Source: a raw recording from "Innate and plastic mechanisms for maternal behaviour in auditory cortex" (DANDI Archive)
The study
Mouse pups away from the nest emit ultrasonic distress calls, and virgin females can learn to retrieve them while co-housed with a mother and litter. The authors imaged calcium in excitatory or inhibitory neurons of the auditory cortex of female mice during pure tones, pup calls and tempo-morphed calls, asking how much call sensitivity is innate and how experience and oxytocin shape it.

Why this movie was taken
It is one of many recordings comparing stages of co-housing. This virgin (C57BL/6) was tested for retrieval every 12 h and imaged 24 h after first retrieving. Two-photon imaging in vivo of inhibitory neurons; a cell brightens as calcium rises with firing. The indicator is not named. Pup calls with changed inter-syllable intervals were played; sound times are not stored. The session label includes 61f, listed as a prototypical call; its other numbers are unexplained. One grey panel, 3.9 frames/s, 58.11 s, excerpted from raw frames 1122-1355 of 2020. A 7-frame (1.8 s) running mean and spatial smoothing blur fast events; fine flicker is photon noise. No motion or bleaching correction; fixed contrast; scale not recorded; orientation may be rotated or mirrored.

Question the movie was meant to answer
Do inhibitory neurons change their calcium signal while morphed calls are played, and if so which cells and when?

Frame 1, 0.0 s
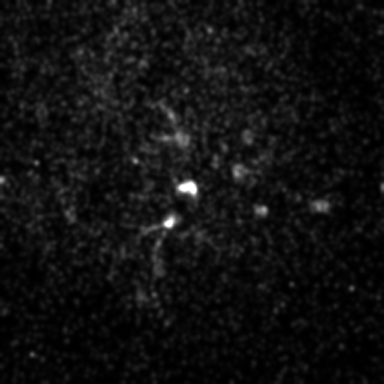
The inhibitory neurons of this virgin female's auditory cortex are a sparse minority scattered among excitatory cells that carry no signal here. In cortex generally, they receive thalamic and local excitatory input and release GABA onto their neighbours, setting how strongly and for how long a sound drives the circuit. When they fire, voltage-gated channels admit calcium, the indicator binds it and the soma brightens, typically outlasting the spikes by hundreds of milliseconds or more. The experiment asks whether changing the gaps between pup-call syllables alters that firing, one day after she first retrieved a pup.

At this moment, about seven cell bodies stand out from a faint background that probably includes fine labelled processes. Two neighbouring somata near the centre are by far the brightest; the lower one sends out two neurites, one of them long and curving, and a dimmer cell above them also shows two processes. Four weaker somata lie to one side. The bright pair may be firing, but a single frame cannot separate high calcium from strong indicator expression or a cell loaded with indicator and unhealthy. The brightest soma is already clipped, so further rises there could be hidden. Dim cells may be quiet, weakly labelled or partly out of focus.

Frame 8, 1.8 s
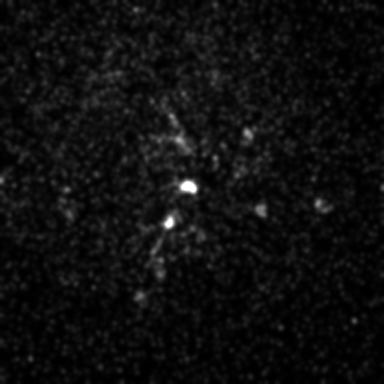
The inhibitory neurons start this excerpt near the top of a shared rise that is already subsiding. The diffuse signal between somata, probably from their fine dendrites and axons, is highest at about 0.3 s and then falls steadily. The soma beside the bright pair falls with it, losing about half its signal by 1.8 s, which is more than photon noise would produce and fits calcium being cleared after firing.

The lower bright soma does not follow at once: it peaks near 1 s, partly clipped, and its long curving neurite remains strong. Neighbouring inhibitory cells can differ like this because subtypes receive different inputs and fire for different times.

The outermost soma looks like a crescent and the two-process cell narrows, but cells this dim yield so few photons that noise alone can redraw an outline. No sideways shift accompanies these changes, so they are weak evidence for tissue movement. Whether a sound preceded the opening rise is unknown.

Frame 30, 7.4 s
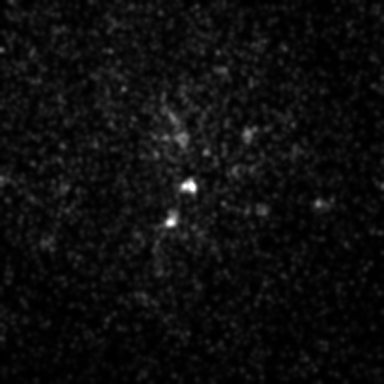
The inhibitory neurons fall to a low level by about 3 s and then brighten in part, with a smaller rise in the fine-process signal centred near 5.9 s. The lower bright soma takes part: it dims to 3 s, brightens to about 6.3 s and starts to fall again. Its long curving neurite fades and returns with it, as expected if calcium changes through the same cell, while its side neurite stays weak.

Two other cells rise separately. A faint body above the two-process cell builds from about 2.8 s, peaks near 4.9 s and has largely faded by 7.4 s, well beyond photon noise and in a fixed place. A faint patch on the far side of the field peaks near 5.6 s. Both are good candidates for brief firing.

The upper bright soma dims until about 4 s but stays far brighter than its neighbours, so it probably combines strong labelling or high resting calcium with real modulation. Its two-lobed arch is probably cytoplasm around an unlabelled nucleus; clipping fills the notch when the cell is brighter. The small body beyond the long neurite dims. A brief depth movement cannot be excluded, but nothing requires one.

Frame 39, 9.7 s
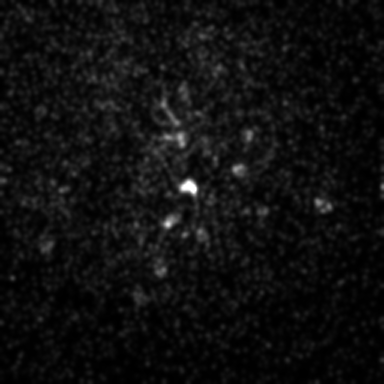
The inhibitory neurons begin to brighten together from about 8.5 s, the clearest shared rise since the opening frames. The soma beside the bright pair nearly doubles by 9.7 s, the upper bright soma gains about a fifth, and the outermost soma, the body at the end of the long neurite and a faint soma next to the lower bright cell all gain signal. Fine processes brighten across the surrounding tissue too, including a thin straight one running up from near the bright pair. Near-simultaneous gain in somata and neurites is what synaptic drive followed by firing would produce; a change of depth would be expected to trade some structures for others.

The response is selective. The lower bright soma dims through the same period, and the weak soma inward of the outermost one stays flat, so not every inhibitory cell is recruited.

The upper bright soma loses its notch as it brightens, probably because clipping fills the gap between its lobes. A faint streak beside the two-process cell's upper process is a different structure from the faint body that peaked earlier, which does not return here.

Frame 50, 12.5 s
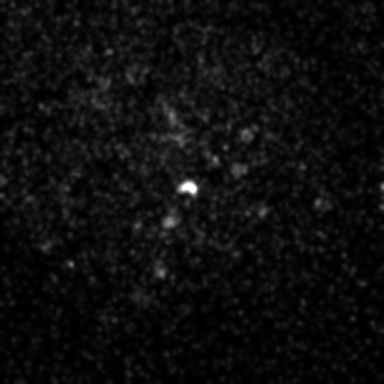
The inhibitory neurons complete a shared rise and fall, peaking near 10.5 s, about ten seconds after the opening maximum. The fine-process signal loses half its gain by about 11.5 s and is near its earlier level by 12.5 s. The soma beside the bright pair and the faint soma next to the lower bright cell peak at 10–10.5 s and fade with it. This course fits a short burst of firing followed by calcium clearance, blurred by the 1.8 s averaging.

Other cells keep different time. The upper bright soma holds its maximum to about 11.3 s before dimming, and its notch reappears as clipping relaxes. The soma level with the two-process cell brightens later, to 11–12 s. The lower bright soma and the weak soma inward of the outermost one show no rise, so a common change in illumination would not explain the pattern.

The two-process cell blurs and its upper process weakens as the field dims. The small body between it and the soma beside the bright pair changes no more than noise allows. A sound could have driven the shared rise, but its time is unknown.

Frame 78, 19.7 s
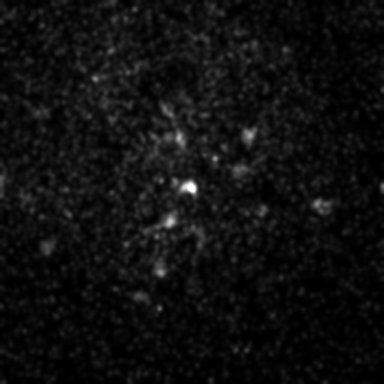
The inhibitory neurons are mostly quiet together until about 19 s, when another shared rise begins. In between, single cells change by themselves. The weak soma level with the two-process cell nearly vanishes by about 14.3 s and then regains strength to a maximum near 17.5 s, a change well above photon noise. The weak soma inward of the outermost one rises and falls at a similar time, while the two-process cell brightens near 14.5 and 17.5 s and dims between and after. These are plausible firing episodes in separate cells, although brief depth movement remains possible.

The upper bright soma falls by about a third of its peak signal to 15–18 s. Its constant dominance therefore does not mean constant calcium.

From about 19 s the fine-process signal climbs again and the lower bright soma brightens steeply, with its side neurite returning at the same time. Signal rising in soma and neurite together fits calcium spreading through one active cell. The outermost soma and the far-side patch gain too. The angular outlines and dots of the dim cells are within what photon noise produces.

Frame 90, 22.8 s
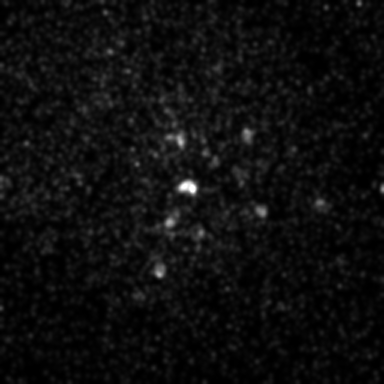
The inhibitory neurons show a second complete shared rise, with fine processes peaking near 20.2 s, again about ten seconds after the one before. Regular spacing like this suggests drive from a repeated event, probably the sound playback, though its times are not stored. In awake mouse auditory cortex, parvalbumin and somatostatin interneurons do show sound-evoked calcium signals (PMC5876454).

The cells recruited are not the same as last time. The lower bright soma roughly doubles to a peak near 20.7 s and then decays over a second or two, its side and long neurites fading with it. The two-process cell also peaks near 20.7 s, and the outermost soma is bright at 20.5 s before dimming. The soma beside the bright pair, which rose clearly at 10 s, does not respond. Changing recruitment could reflect different calls or trial-to-trial variability.

The far-side patch fades as the rise ends. The body at the end of the long neurite brightens a second time near 22.6 s, when the field has become quieter, so it may fire separately. The weak soma inward of the outermost one starts to brighten at the end of the interval.

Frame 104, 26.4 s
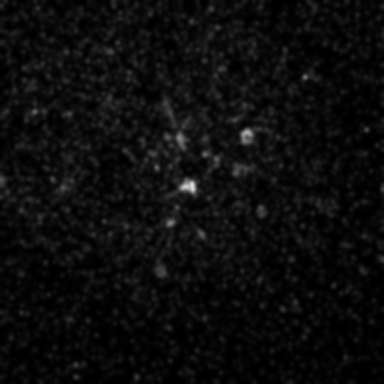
The inhibitory neurons return to a low shared level, while two weak somata show calcium changes of their own. The soma inward of the outermost one peaks near 24 s at about twice its earlier signal and has fallen back by 26 s. A rise and fall lasting a few seconds in one fixed soma is the best single-cell firing candidate so far.

The soma level with the two-process cell then brightens from about 23.6 to 26.4 s. It also looks like a ring, probably because rising cytoplasmic indicator surrounds a darker nucleus; GCaMP-type indicators are often, though not always, excluded from it (PMC5904127). Since its whole signal grows as the ring appears, the ring does not argue against firing.

Most other cells dim. The upper bright soma falls to about its lowest level by 26.4 s and its notch deepens, the lower bright soma shrinks to a compact spot, and the outermost soma fades. Fine-process signal falls too. The two-process cell shows its upper process at 24–25 s before dimming. The spots visible on the far side are not the patch that brightened earlier, which stays faint.

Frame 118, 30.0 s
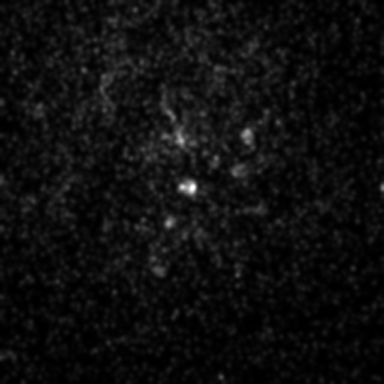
The inhibitory neurons reach their quietest shared state near 29 s and then begin a third shared rise, first seen as fine processes brightening around and above the two-process cell. Their signal is climbing steeply at 30.0 s, about ten seconds after the last such rise. The two-process cell brightens with them, its soma and upper process together, and a winding process farther out nearly doubles. Calcium entering dendrites and axons as they are driven explains this better than a new slice, because diffuse gain appears in several parts of the field and the labelled structures stay in place.

Before that, the soma level with the two-process cell completes a separate rise, peaking near 27.5 s and falling by nearly half by 29.7 s. This is a plausible firing episode in one cell. Its ring appearance fades as it dims.

The soma beside the bright pair becomes more compact but gains little. The upper bright soma stays near its minimum, and the weak soma inward of the outermost one flickers weakly. The streaks and short processes shown by dim cells are too close to photon noise to interpret individually.

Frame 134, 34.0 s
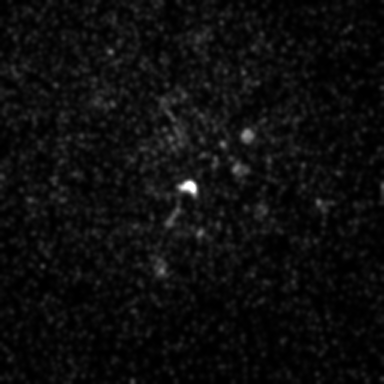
The inhibitory neurons complete the third regular shared rise: fine processes peak near 30.7 s, gain more than at the previous two rises and lose half that gain by about 32.3 s. The two-process cell peaks with them and then falls to less than half its maximum by 33.5 s. Its upper process weakens too, although a thin straight stretch outlasts the soma's visible outline. The decline is a credible calcium decay after synchronous drive, with dim remnants broken up by photon noise.

Other participants respond less strongly. The lower bright soma, the soma beside the bright pair and the soma level with the two-process cell all peak at about 31–31.5 s. The body at the end of the long neurite does not rise, so recruitment is again selective.

The upper bright soma differs: it brightens slowly from about 30 to 34 s instead of rising and falling with the field, as accumulating calcium or slower input might cause. As the lower bright soma dims it takes a rod-like outline pointing toward its partner, perhaps because a short process stands out once the soma weakens. The outermost soma reappears faintly.

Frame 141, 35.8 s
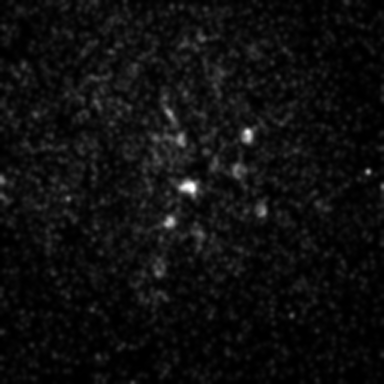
The inhibitory neurons brighten together again from about 34.8 s, in a smaller shared rise that falls between the larger ten-second ones. The soma level with the two-process cell gains about half its signal above background, the two-process cell regains its soma and upper process, and the lower bright soma and the weak soma inward of the outermost one also climb. Fine processes sharpen across the surrounding tissue at the same time. Common excitatory drive to several inhibitory cells would do this.

The rise starts roughly five seconds after the previous one, about half the usual spacing, as did the small rise near 5–6 s. A stimulus schedule with more than one event per cycle could explain it, but spontaneous activity could too.

Not every cell joins. The outermost soma dims slightly, the soma beside the bright pair stays level despite its ring-like look, and the upper bright soma loses its comma outline without a clear gain, so its earlier slow rise has reached a plateau. The lower bright cell's change from rod to compact body comes with a real gain in its signal, as expected if its soma is filling with calcium.

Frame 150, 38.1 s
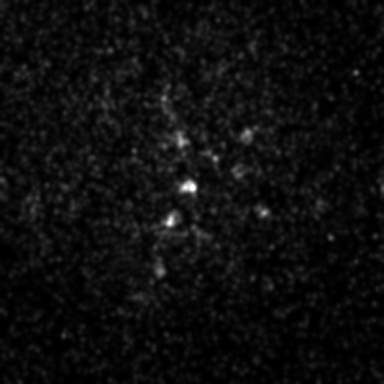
The inhibitory neurons pass the peak of the smaller shared rise and start to decay. Fine processes are brightest near 36.6 s and close to their earlier level by 38.1 s. The soma level with the two-process cell reaches its highest level so far near 36.4 s and loses nearly half of its signal by 38.1 s. The weak soma inward of the outermost one peaks near 36.0 s, the lower bright soma near 36.8 s and the body at the end of its long neurite near 37 s. This staggered but overlapping sequence fits several cells firing after a common drive, then clearing calcium.

The lower bright cell's side and long neurites brighten alongside its soma, which supports calcium filling the cell. Its soma stays raised at 38.1 s, so it may still be firing. The two-process cell also keeps its signal while its upper process fades.

The soma beside the bright pair shows a ring around a dark centre, probably cytoplasm around its nucleus, but its total signal hardly changes. The small body near the two-process cell appears sharper without a gain above noise.

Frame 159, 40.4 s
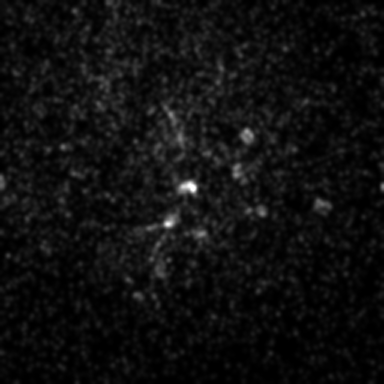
The inhibitory neurons begin a fourth regular shared rise at about 39.2 s, again ten seconds after the third large one. The outermost soma leads: it climbs from very low signal at 38.1 s to a maximum near 40.4 s, well beyond photon noise. The faint soma next to the lower bright cell also gains early, and the soma level with the two-process cell, the soma beside the bright pair and both bright somata are climbing by 40.4 s. Fine-process signal rises across the field.

The lower bright cell's side neurite sharpens, followed by its long curving one, while its soma gains too. Soma and neurites brightening together fit calcium entry through the cell better than a plane sliding along its processes.

The two-process cell goes the other way, losing about a quarter of its signal above background and appearing as a thin line. It may have stopped firing, or active inhibitory neighbours may be suppressing it, since cortical interneurons commonly inhibit one another; the movie cannot show which. The ring seen in the soma level with it is probably cytoplasm around its nucleus and does not conflict with rising calcium.

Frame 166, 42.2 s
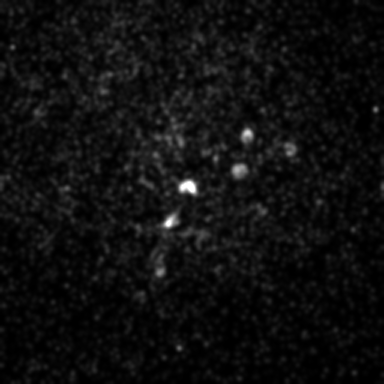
The inhibitory neurons show their broadest shared rise so far, with fine processes peaking at 41.0 s. The lower bright soma peaks at 41–41.5 s with both neurites bright, the faint soma next to it peaks near 40.8–41.5 s, and the soma level with the two-process cell stays high to 42 s. The soma beside the bright pair gains strongly, and a ring-shaped soma beyond the level one rises from nearly nothing at 40 s to a clear cell by 42 s. It was too quiet or weak to see before. The upper bright soma brightens as well, with clipping hiding part of its gain.

This regular synchronous rise is the strongest evidence yet for common drive, probably a sound. Its cells stay in place, and a depth change would not readily explain why separate somata and neurites gain on the same schedule as earlier.

Two cells oppose it. The outermost soma, which led the rise, drops back by about 42 s, as calcium cleared after an earlier short burst could. The two-process cell continues to dim and its process breaks up, consistent with less firing or inhibition by its active neighbours, although low photon counts exaggerate the fragmentation.

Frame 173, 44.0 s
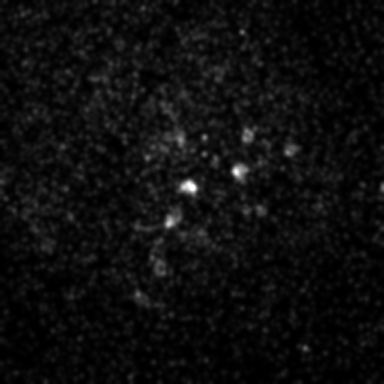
The inhibitory neurons return from the shared rise, but the soma beside the bright pair keeps brightening to about 44.0 s. Fine-process signal has already settled by 43.5 s, and the lower bright soma, the soma level with the two-process cell and the upper bright soma are all dimming. The first cell therefore outlasts the common drive by several seconds, as sustained spiking, a longer-lasting input or slower calcium clearance in that cell could cause. Its gain is many times its photon noise and its position is unchanged, so it is the strongest single-cell response seen so far. Brighter signal on one side may be an off-centre nucleus or noise and does not argue against calcium.

The newly visible ring-shaped soma also stays bright, so at least two neighbouring cells prolong their activity. The level soma looks patchy because its signal is falling and photon noise breaks up its outline.

The two-process cell stops dimming and begins to recover. If it had been inhibited during the shared rise, recovery as most neighbours quieten is expected, but this remains a guess. The lower bright cell's side neurite stays visible while its soma fades, without a clear pattern.

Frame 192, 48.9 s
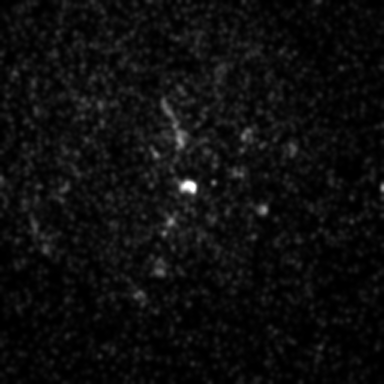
The inhibitory neurons remain at a low shared level while the soma beside the bright pair finishes a prolonged response. It dims steadily from near 44 s, is halfway down by about 46.5 s and reaches baseline by 48.1 s. That is slower than the one to two seconds in which the field's shared rises lose half their gain, so it probably continued to spike at a falling rate or clears calcium more slowly. A plane leaving the cell is less likely, because other labelled structures do not drift away with it. Its triangular and broken outlines appear as photon counts fall.

The ring-shaped soma farther out stays bright to about 48 s and then drops. As these two decline, the weak soma inward of the outermost one rises between about 46 and 47.9 s, apparently by itself. The patch on the far side of the field has a brief maximum near 45.3 s. Single inhibitory cells therefore become active at different times between shared rises.

The two-process cell recovers, its upper process becoming distinct from about 45.6 s. The lower bright soma fades to a small spot with its neurites, consistent with falling calcium. The upper bright soma stays strong with an arched outline.

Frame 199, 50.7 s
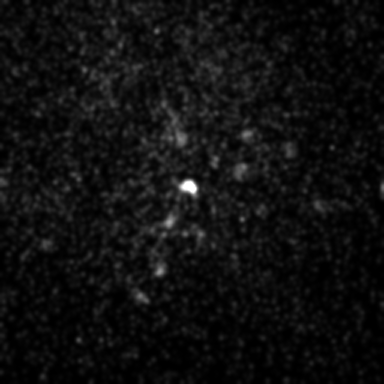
The inhibitory neurons begin a fifth regular shared rise from about 49.5 s, with fine processes climbing steeply by 50.4 s. The spacing is again ten seconds, which strengthens the case for repeated external drive, probably sound playback. The soma beside the bright pair, the lower and upper bright somata, and the faint soma next to the lower one all gain signal by 50.7 s. The outermost soma reappears from 50.2 s, and the ring-shaped soma begins to brighten again. A row of beads beside the lower bright soma is probably one of its neurites becoming visible as calcium rises, although noise contributes to the beading.

The weak soma inward of the outermost one fell just before this, from its maximum near 48 s to a low level by 49.3 s. A fall over a second or so is compatible with a short calcium transient, so its earlier isolated firing remains plausible.

The two-process cell does not join; its soma holds or weakens slightly while its upper process blurs. The upper bright soma loses its notch as it brightens, as clipping between its lobes would cause.

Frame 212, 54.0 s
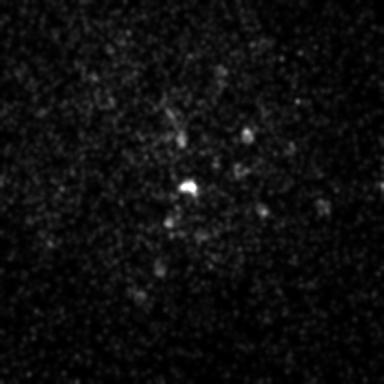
The inhibitory neurons reach the peak of the fifth regular shared rise near 51.2 s and then quieten, the field losing half its gain by about 52.7 s. The upper bright soma holds its highest level from about 51 to 52.5 s; the soma beside the bright pair peaks near 51.7 s, the lower bright soma near 52.2 s, and the outermost and ring-shaped somata and the faint one next to the lower bright cell are all raised at 51–52 s. The lower bright cell's side and long neurites brighten and fade with its soma. Calcium entering several driven inhibitory cells at once explains this sequence.

Two weak somata follow later. The one inward of the outermost soma peaks near 52.7 s, and the one level with the two-process cell climbs until about 54.0 s. They may receive slower or indirect input, or may be firing independently. The body at the end of the long neurite dims while its neighbours rise.

The two-process cell again shows no rise, so its weak involvement in the last two cycles differs from its strong one near 30 s. The patchy ring left by the soma beside the bright pair fits falling signal plus photon noise.

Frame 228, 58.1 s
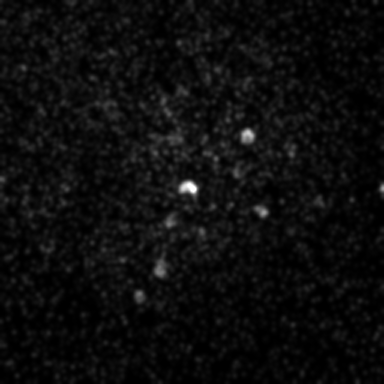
The inhibitory neurons end with a selective rise in a few cells while the field as a whole stays near its quietest level. From about 56.8 s the soma level with the two-process cell, the weak soma inward of the outermost one and the two bodies beyond the lower bright cell brighten together, and the ring-shaped soma recovers weakly. Fine-process signal does not climb with them, unlike at the regular shared rises. Local input to a subset, or spontaneous firing, could explain that difference. The excerpt ends before these cells peak, so their decay is not seen.

Other cells go the other way. The two-process cell falls to about its lowest level and its soma becomes hard to see, the outermost soma dims from about 56 s, and the upper bright soma weakens and shows a clean arch again. Such opposing changes may reflect different inputs or inhibition between interneurons; small depth movements cannot be fully excluded. The rings seen near 54.8–55.3 s are compatible with nuclei or photon noise.

The regular shared rises earlier in the excerpt probably follow sound playback, but without sound times neither they nor this last event can be assigned to a particular call interval.

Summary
Auditory cortical inhibitory neurons in general receive thalamic and local excitatory input and release GABA, which limits how strongly and how long sounds drive the circuit. Here, one day after this virgin first retrieved, they repeatedly brightened together. The signal of fine processes between somata was high at the start and peaked again near 10.5, 20.2, 30.7, 41.0 and 51.2 s, roughly every ten seconds, usually losing half its gain within one to two seconds. Smaller rises came near 5.9 and 36.6 s. Each large rise recruited a different mixture of cells: the lower bright soma joined at all but the 10 s one, the soma beside the bright pair at all but the 20 s one, and the two-process cell dimmed at 41 s. Between rises, single somata brightened separately. Labelled structures stayed in place with no progressive change of slice. The rings, crescents and broken neurites of dim cells are within what photon noise produces, so they do not show focus drift; brief depth movements cannot be excluded.

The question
The movie gives a partial answer: inhibitory neurons do change their calcium signal, on a regular schedule that makes sound-driven activity likely. The lower bright soma roughly doubles near 20 s; the soma beside the bright pair rises at 10, 41 and 51 s, outlasting the shared rise at 41 s by peaking near 44 s and returning to baseline by 48.1 s. The upper bright soma is modulated too, with clipping hiding part of its gain. In another recording from this mouse, with tones, shared rises fall on a schedule of about five seconds, which supports stimulus timing. An artefact at the start of each trial is less likely, because some cells stay flat or dim while others rise. Sound times are missing, so no rise can be assigned to a call or inter-syllable interval, and tuning to tempo cannot be judged. One excerpt also cannot show an effect of co-housing or retrieval.

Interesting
1. The same regular event recruits different inhibitory cells each time. Different morphed calls, or trial-to-trial variability, could cause this. Confidence is high that recruitment differs and low about why. Aligning all trials to stored sound times would separate the two.

2. The soma beside the bright pair keeps brightening after the shared rise near 41 s, while the two-process cell dims during it. Subtypes with sustained or transient firing, or inhibition between interneurons, could explain this. Confidence is moderate for the timing and low for the mechanism. Subtype staining and paired recording would test it.

3. The lower bright cell's long neurite brightens and fades with its soma, whereas the body where it ends often keeps different time. The neurite therefore probably belongs to the lower bright cell and the body is probably a second soma; contact is unproven. A depth stack could trace the process, and electron microscopy or paired recording could test for a synapse.

